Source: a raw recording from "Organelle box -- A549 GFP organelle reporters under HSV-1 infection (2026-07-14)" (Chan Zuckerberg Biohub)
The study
Live A549 human lung adenocarcinoma cells, each well carrying one GFP-tagged organelle marker, are left uninfected or infected with mCherry-tagged herpes simplex virus 1 (HSV-1) at MOI 3 and imaged on a spinning-disk confocal every 3 h.

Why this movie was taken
It is one of 32 infected fields (wells C6, D6) filmed with this marker, alongside 17 uninfected fields (A6, B6), in a collection pairing organelle reporters with viral and nuclear signals. This field is in well D6 and was not chosen for what it shows. Top left: GFP-tagged ATP1B3, a plasma membrane marker (maximum projection, which may not span the cells' whole depth). Top right: label-free phase, one plane. Bottom left: the virus's mCherry, which fills infected cells, one plane. Bottom right: Hoechst (DNA), one plane. Six frames, at 0, 3, 6, 9, 12 and 15 h after virus was added; 0.351 µm per pixel. Cells can move, divide or detach unseen between frames. Fluorescence is shown with gamma 0.7 and fixed contrast; the brightest parts can saturate. Bleaching, drift and focus are not corrected.

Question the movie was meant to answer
Do the ATP1B3 signal, cell shape, nuclei and viral mCherry change over 15 h after virus is added, and if so, when and in which cells?

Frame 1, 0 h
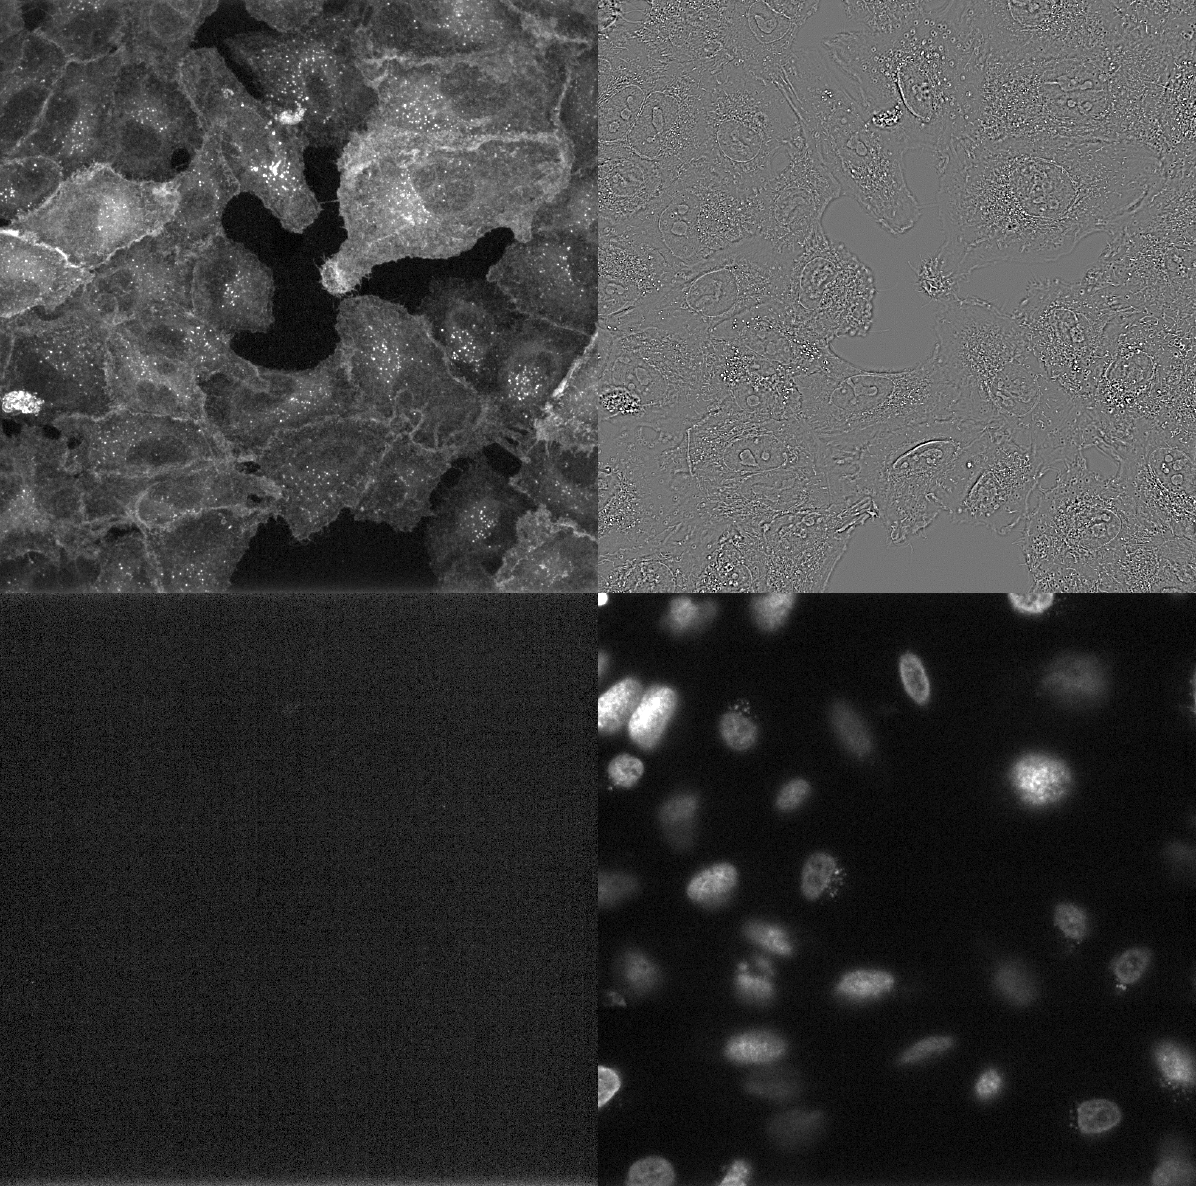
These A549 epithelial cells form a spread, nearly confluent sheet, each carrying GFP on ATP1B3, the β3 subunit of the Na⁺/K⁺-ATPase. In general, the β subunit pairs with the catalytic α subunit in the ER and escorts it to the cell surface, where the pump exports Na⁺, imports K⁺ and so helps set cell volume and membrane potential; endocytosis and recycling keep some of it inside. The reporter fits that: it covers the cell surfaces, sharpens at cell-cell borders and ruffled free edges, and marks puncta clustered near many nuclei, probably endosomes, lysosomes or Golgi carriers. Expression differs between cells, with a few much brighter than their neighbours.

HSV-1 has just been added. From other work, its capsids dock at nuclear pores and release DNA, viral genes switch on in sequence, and replication compartments displace host chromatin before cells round up or fuse. The experiment asks when this reaches the pump and the membrane.

At present the cells look uninfected. Viral mCherry is at background, so no detectable viral expression has begun, though virions may already be bound or entering. The cells are flat and adherent, phase shows nucleoli, and nuclei are mostly smooth ovals of varied size and Hoechst intensity, some blurred by lying off the focal plane.

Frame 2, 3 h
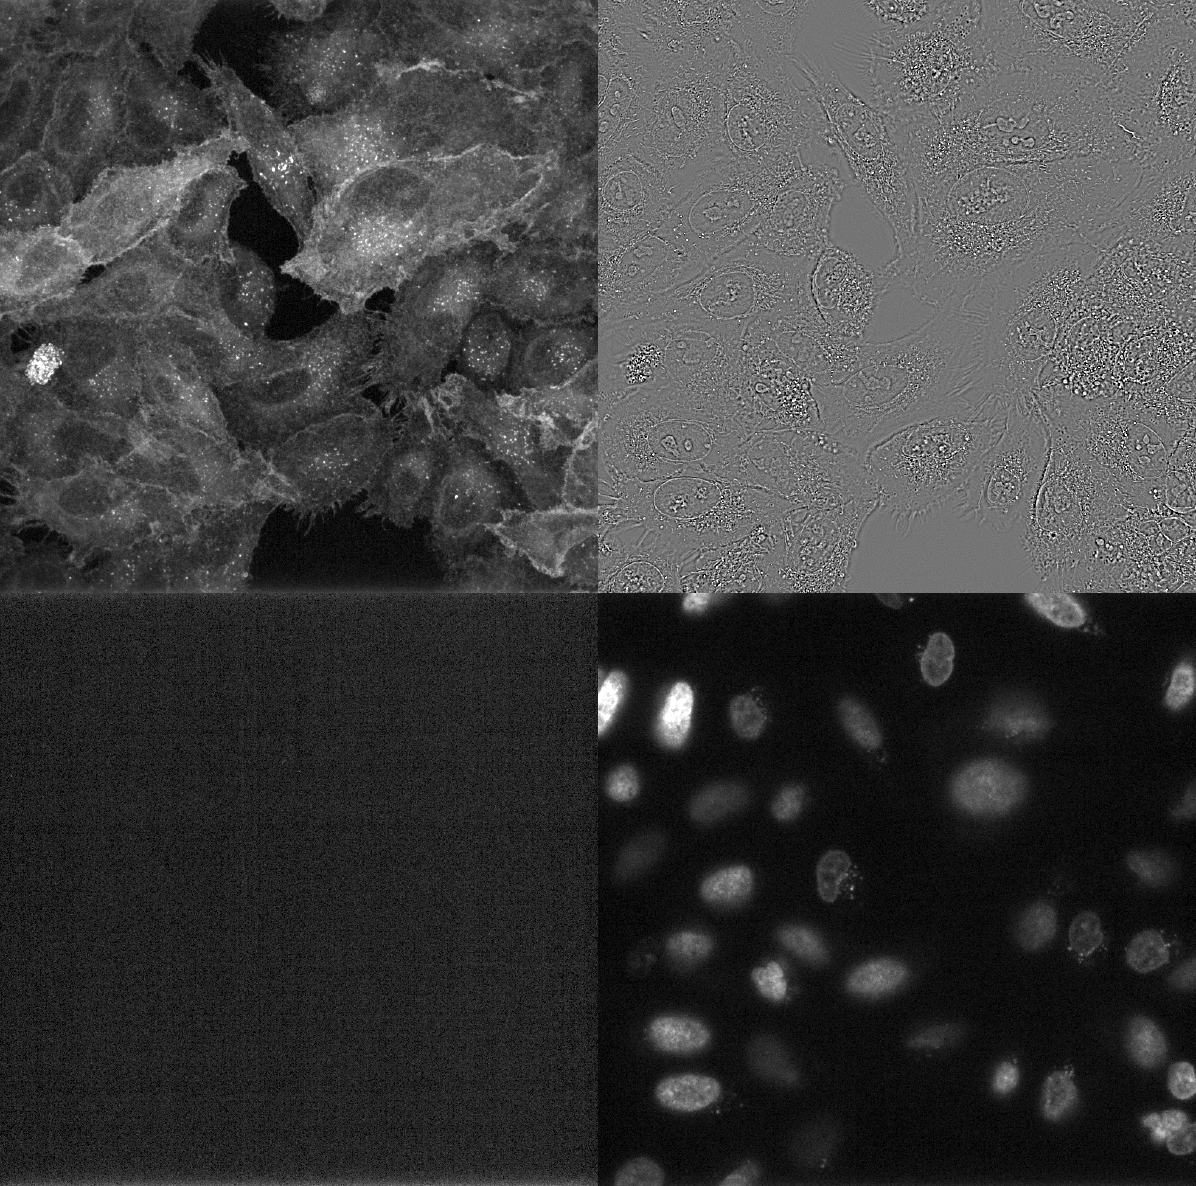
The cells are still moving and reshaping much as an uninfected sheet might, with no detectable viral expression: mCherry remains at background everywhere. At 3 h that does not rule out infection. In other HSV-1 work, immediate-early and early genes can be active by now, and this reporter may need more time to accumulate and mature.

Migration has narrowed the central gap, as the large ATP1B3-bright cell beside it spreads inward and its neighbour stretches into a spindle. Several borders now carry fine ATP1B3-lined spikes, probably retraction fibres left where cells pulled back, though filopodia are possible. Some cells on the right look more granular and compact, which could be early contraction or simply crowding.

ATP1B3 still marks the cell surfaces and perinuclear puncta, so the pump subunit shows no clear redistribution. Nuclei mostly remain smooth ovals without obvious chromatin displacement; the large nucleus that looks dimmer and smoother is also less sharply focused. Small Hoechst-positive dots beside several nuclei were already present at 0 h, so they are not a sign of viral replication.

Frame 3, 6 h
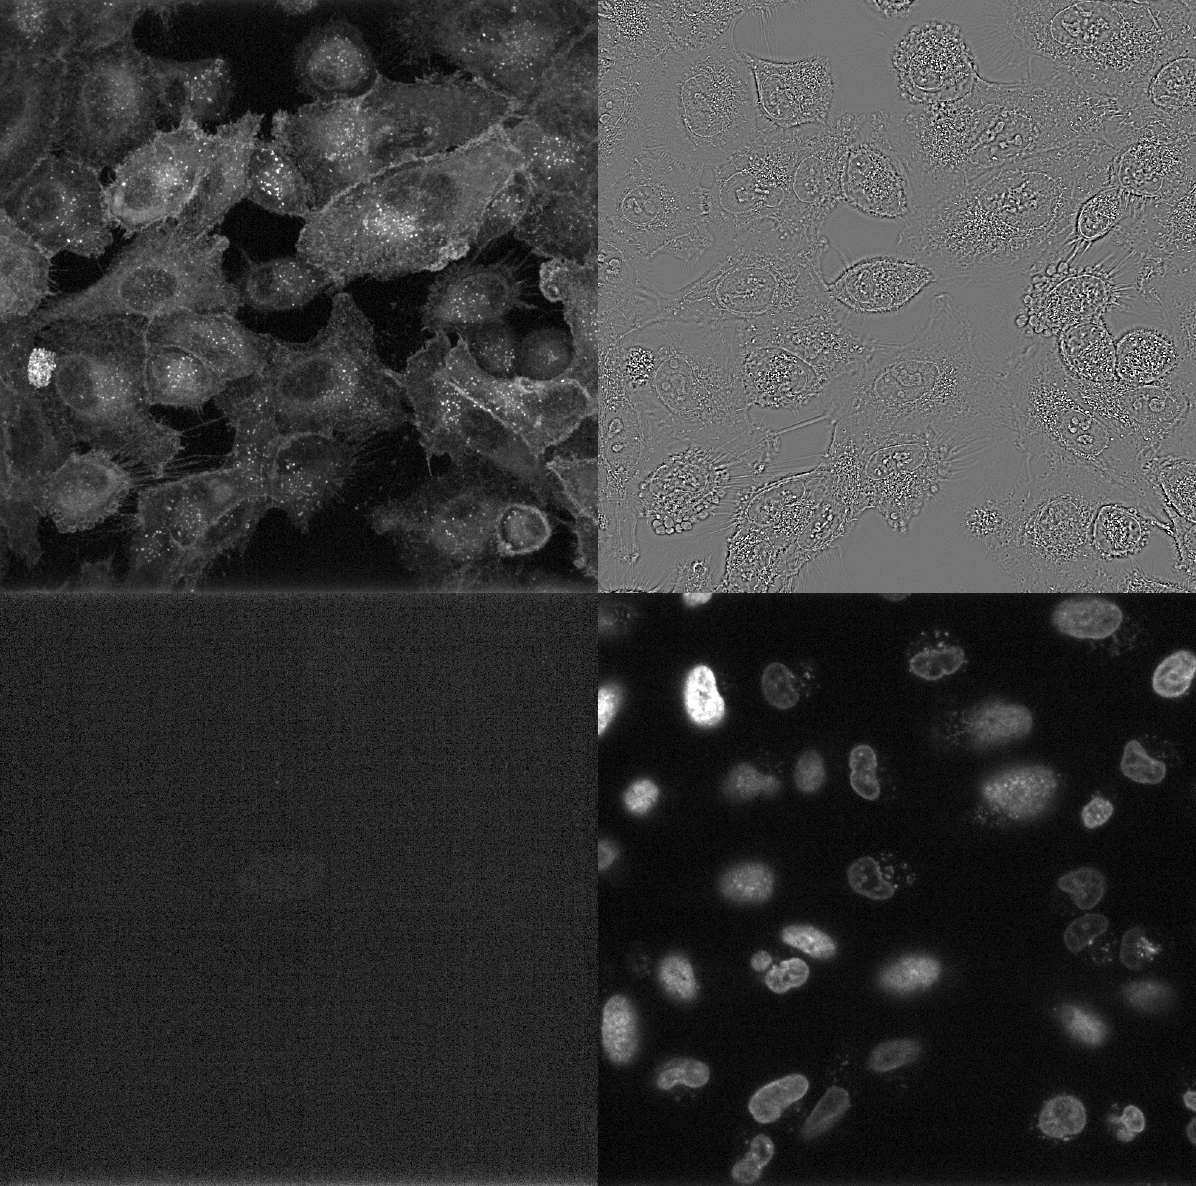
The sheet is now coming apart as many cells contract, the first clear cytopathic change. Cell-free area has more than doubled since 3 h, whereas uninfected fields from the same experiment keep closing their gaps and show no such rounding, so infection is the likely cause rather than imaging or culture stress. Several cells have become compact or rounded with blebbed edges, and long ATP1B3-lined retraction fibres still tether some to their old footprints. The granular cells on the right are among those rounding, so early contraction now looks likelier than crowding.

Viral expression is just becoming detectable: one lens-shaped cell about 30 µm long, beside the central gap, shows mCherry barely above background. Its nucleus is indented and rim-stained. Many mCherry-negative cells also round up, probably because infection changes shape before the reporter accumulates.

More nuclei are kidney-shaped or lobed. Lobes and rims alone also occur in uninfected cells, and sharper focus as cells thicken may reveal them; a rim around a darker interior is more telling, and here it marks the lens-shaped cell and the blebbed round cell at the top. Both fit chromatin displacement by replication compartments.

ATP1B3 still marks surfaces and perinuclear puncta, but its signal per cell-covered area is about a quarter lower than at 3 h, slightly more than the fall in uninfected fields, so any loss of the pump subunit is only beginning.

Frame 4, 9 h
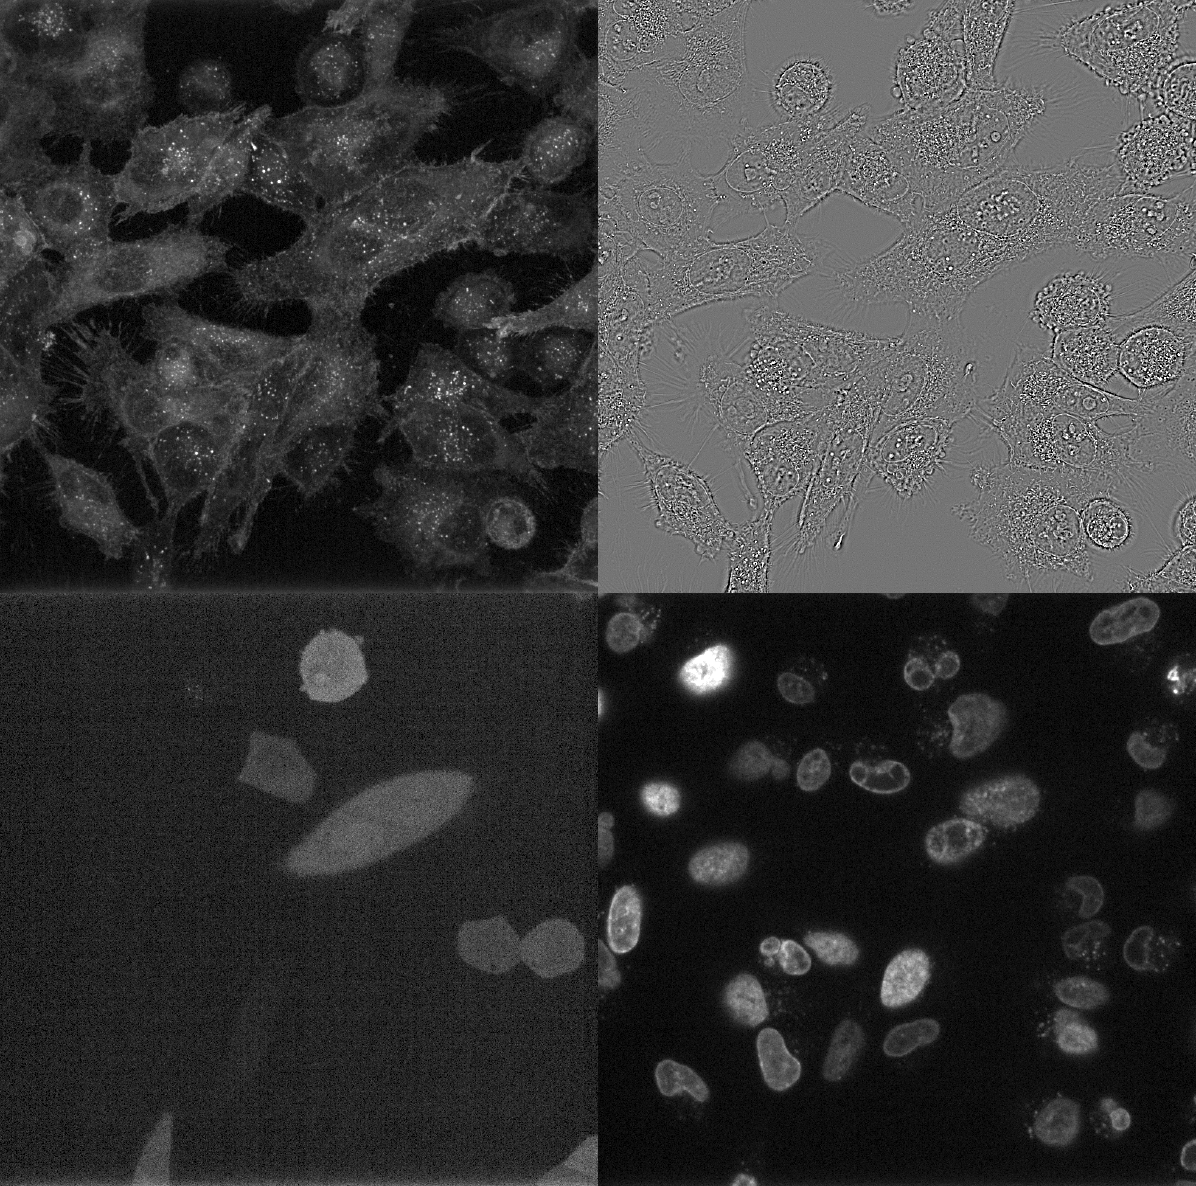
HSV-1 gene expression is now unmistakable but unevenly timed. About seven cells carry mCherry, most strongly the rounded, bleb-edged cell at the top, while one thin spindle is barely positive and most cells remain at background. Cells probably differ in how much virus they received and how their nuclei handled it; in other HSV-1 work, onset varied by more than 3 h even at MOI 5 (PMC5671993).

The large positive cell at the centre is the one that was brightest for ATP1B3, and it may have fused with the small lens-shaped cell that glowed first. At 6 h mCherry filled only that small cell; now it evenly fills a body several times larger, which contains two abutting nuclei, one hollow, and the small cell is no longer separate. Fusion is usually rare in HSV-1 infection (PMC5962101), and independent infection of the large cell with the small one lying over it remains possible.

The clearest positive cells have abnormal nuclei: hollow and rim-stained, or split into ring-like lobes as in the single top cell. This strengthens the case for replication compartments pushing host chromatin outward, though Hoechst alone cannot show viral DNA.

Shape follows expression only loosely. Paired round cells now express mCherry, but the blebbed lower-left cell has flattened again without it, so not all 6 h contraction was progressive.

ATP1B3 still marks surfaces and puncta, yet its signal per cell-covered area is about half that at 0 h, in mCherry-negative cells too. Uninfected fields keep about three-quarters or more, so bleaching explains only part.

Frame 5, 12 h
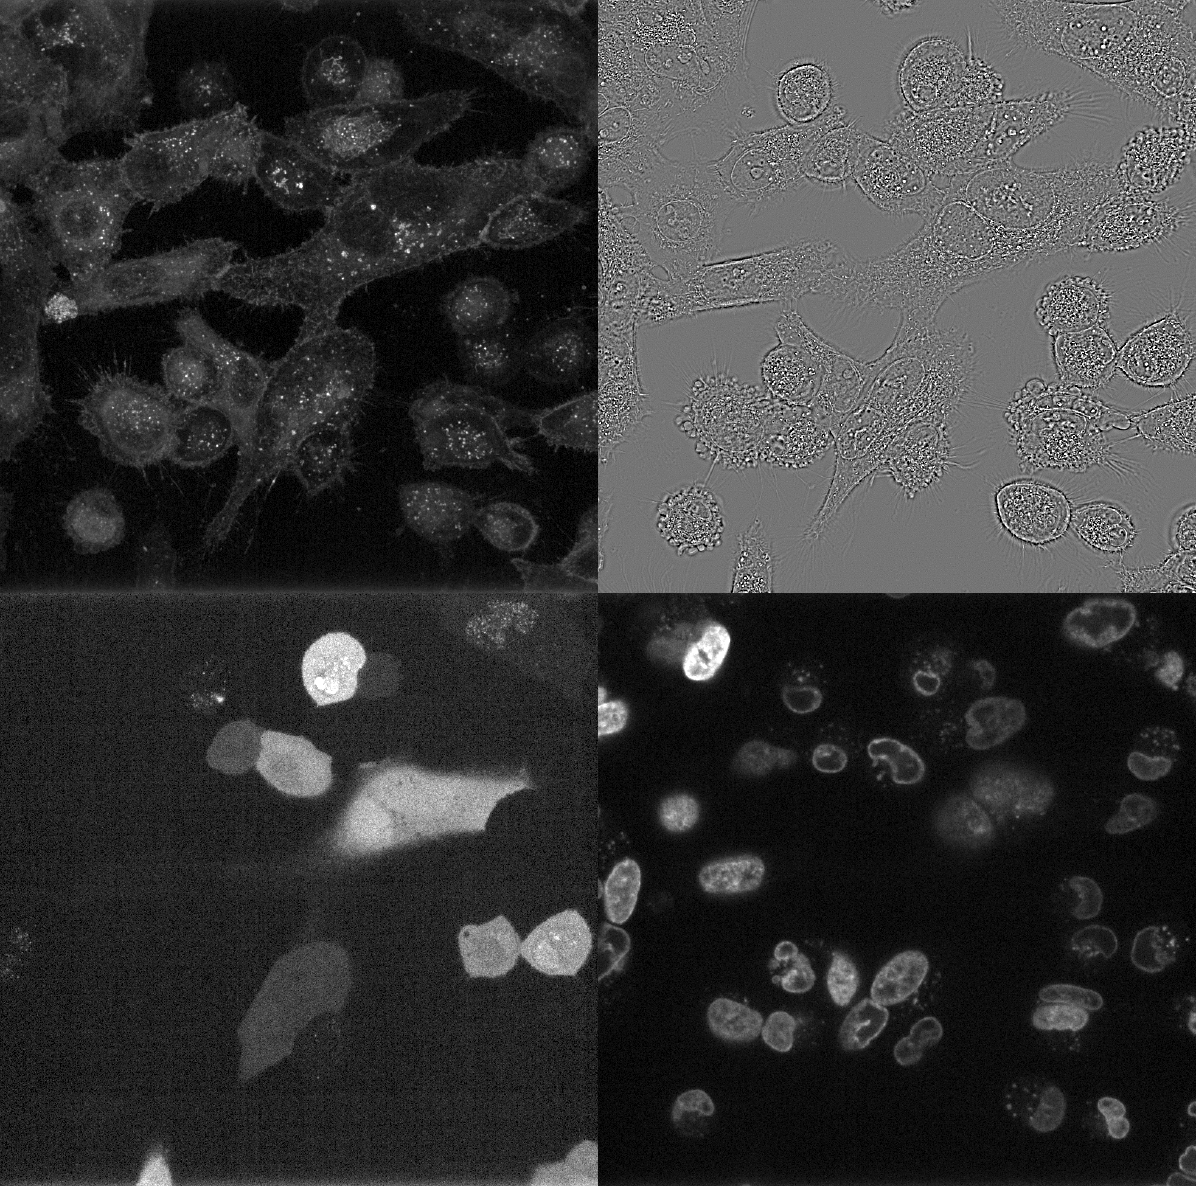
HSV-1 expression accelerates in cells that were already positive while new cells join them. mCherry rises strongly in the top rounded cell, the paired round cells and the large central cell. It appears weakly in two more round cells, each beside a bright one, and in a flat cell at the upper edge of the field, which also carries mCherry puncta. Late starts could reflect slower first infection; local spread is possible but unproven.

The central cell now has a ragged outline and still holds two abutting nuclei; mCherry is densest over the nucleus that was hollow at 9 h. A lower central cell, joined to it by a broad process, has turned faintly positive, and the weak 9 h spindle's nucleus apparently now lies within its outline. Sharing by fusion could explain this, but overlap or separate infection is not excluded.

Contraction spreads well beyond mCherry-positive cells: lower-left and lower-right cells round or bleb while negative. The lower-left cell's 9 h flattening was therefore only temporary, and its nucleus is now a rim-stained crescent. More nuclei form crescents or hollow rims, some in negative cells, consistent with viral replication preceding visible reporter.

ATP1B3 still outlines cells, but its signal per cell-covered area has fallen to about two-fifths of its 0 h level, well below uninfected fields, and equally in positive and negative cells. Against this dimmer surface, large bright bodies stand out in the central cell and another positive cell, perhaps through altered endosomal traffic or compaction.

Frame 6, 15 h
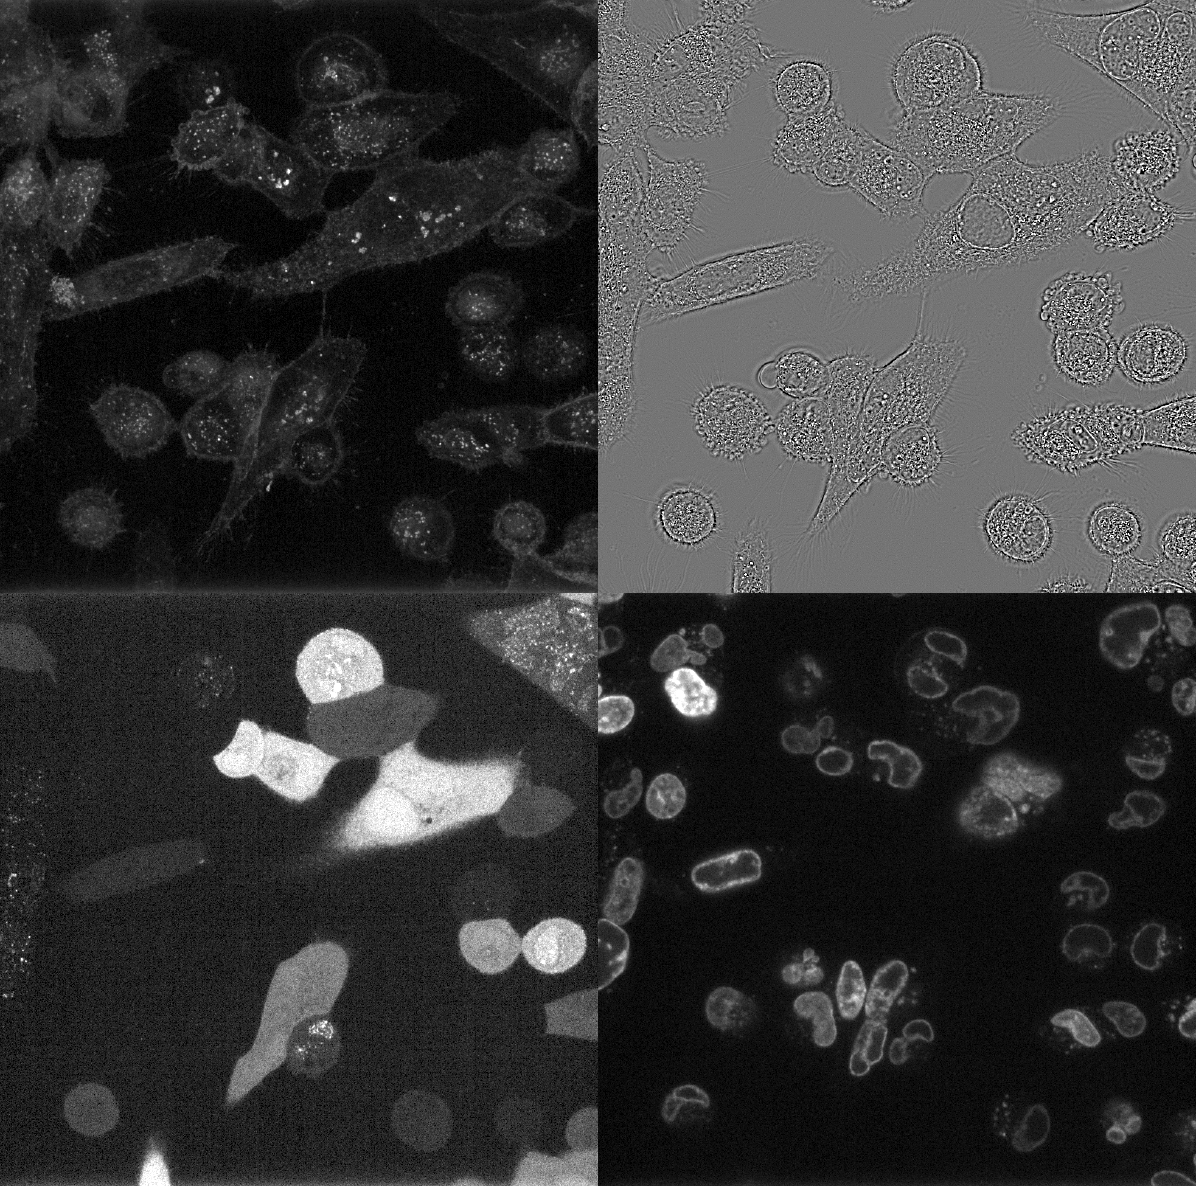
HSV-1 gene expression now reaches many more cells. Fresh weak mCherry fills the cell beneath the top round cell, the left spindle, a cell touching the ragged central one, and several isolated round cells. Isolated cells turning positive fit slow starts from the original inoculum, although virus released into the medium could also contribute.

Shape and nuclear change came before the reporter in the same cells. The lower-left cell, now smooth and round after losing most of its blebs, and its lower-right counterpart were already rounded but negative at 12 h and now glow. The crescent-nucleus cell above the bright round pair on the right has become faintly positive. In the left spindle, a speckled nucleus has become a hollow, rim-stained shell as mCherry appears, as expected if replication compartments displace chromatin.

The top bright cell has enlarged and its dim neighbour is no longer separate, so it may have absorbed it. However, its two ring-like nuclear profiles resemble the lobes it already had at 9 h, so they do not show fusion; swelling, or the neighbour detaching or slipping beneath, fits too. The brightened pair beside them keeps a visible boundary, and the lower central cell brightens despite retracting from above to a thin ATP1B3-lined tether.

ATP1B3 still outlines cells, but its signal per cell-covered area is about one-third of the 0 h level, in positive and negative cells alike, while uninfected fields keep about two-thirds or more. Much of the tagged pump subunit has probably been lost, perhaps through host shutoff and turnover; rounded cells outside the projection could add to the dimming. Large bodies persist in some strongly positive cells.

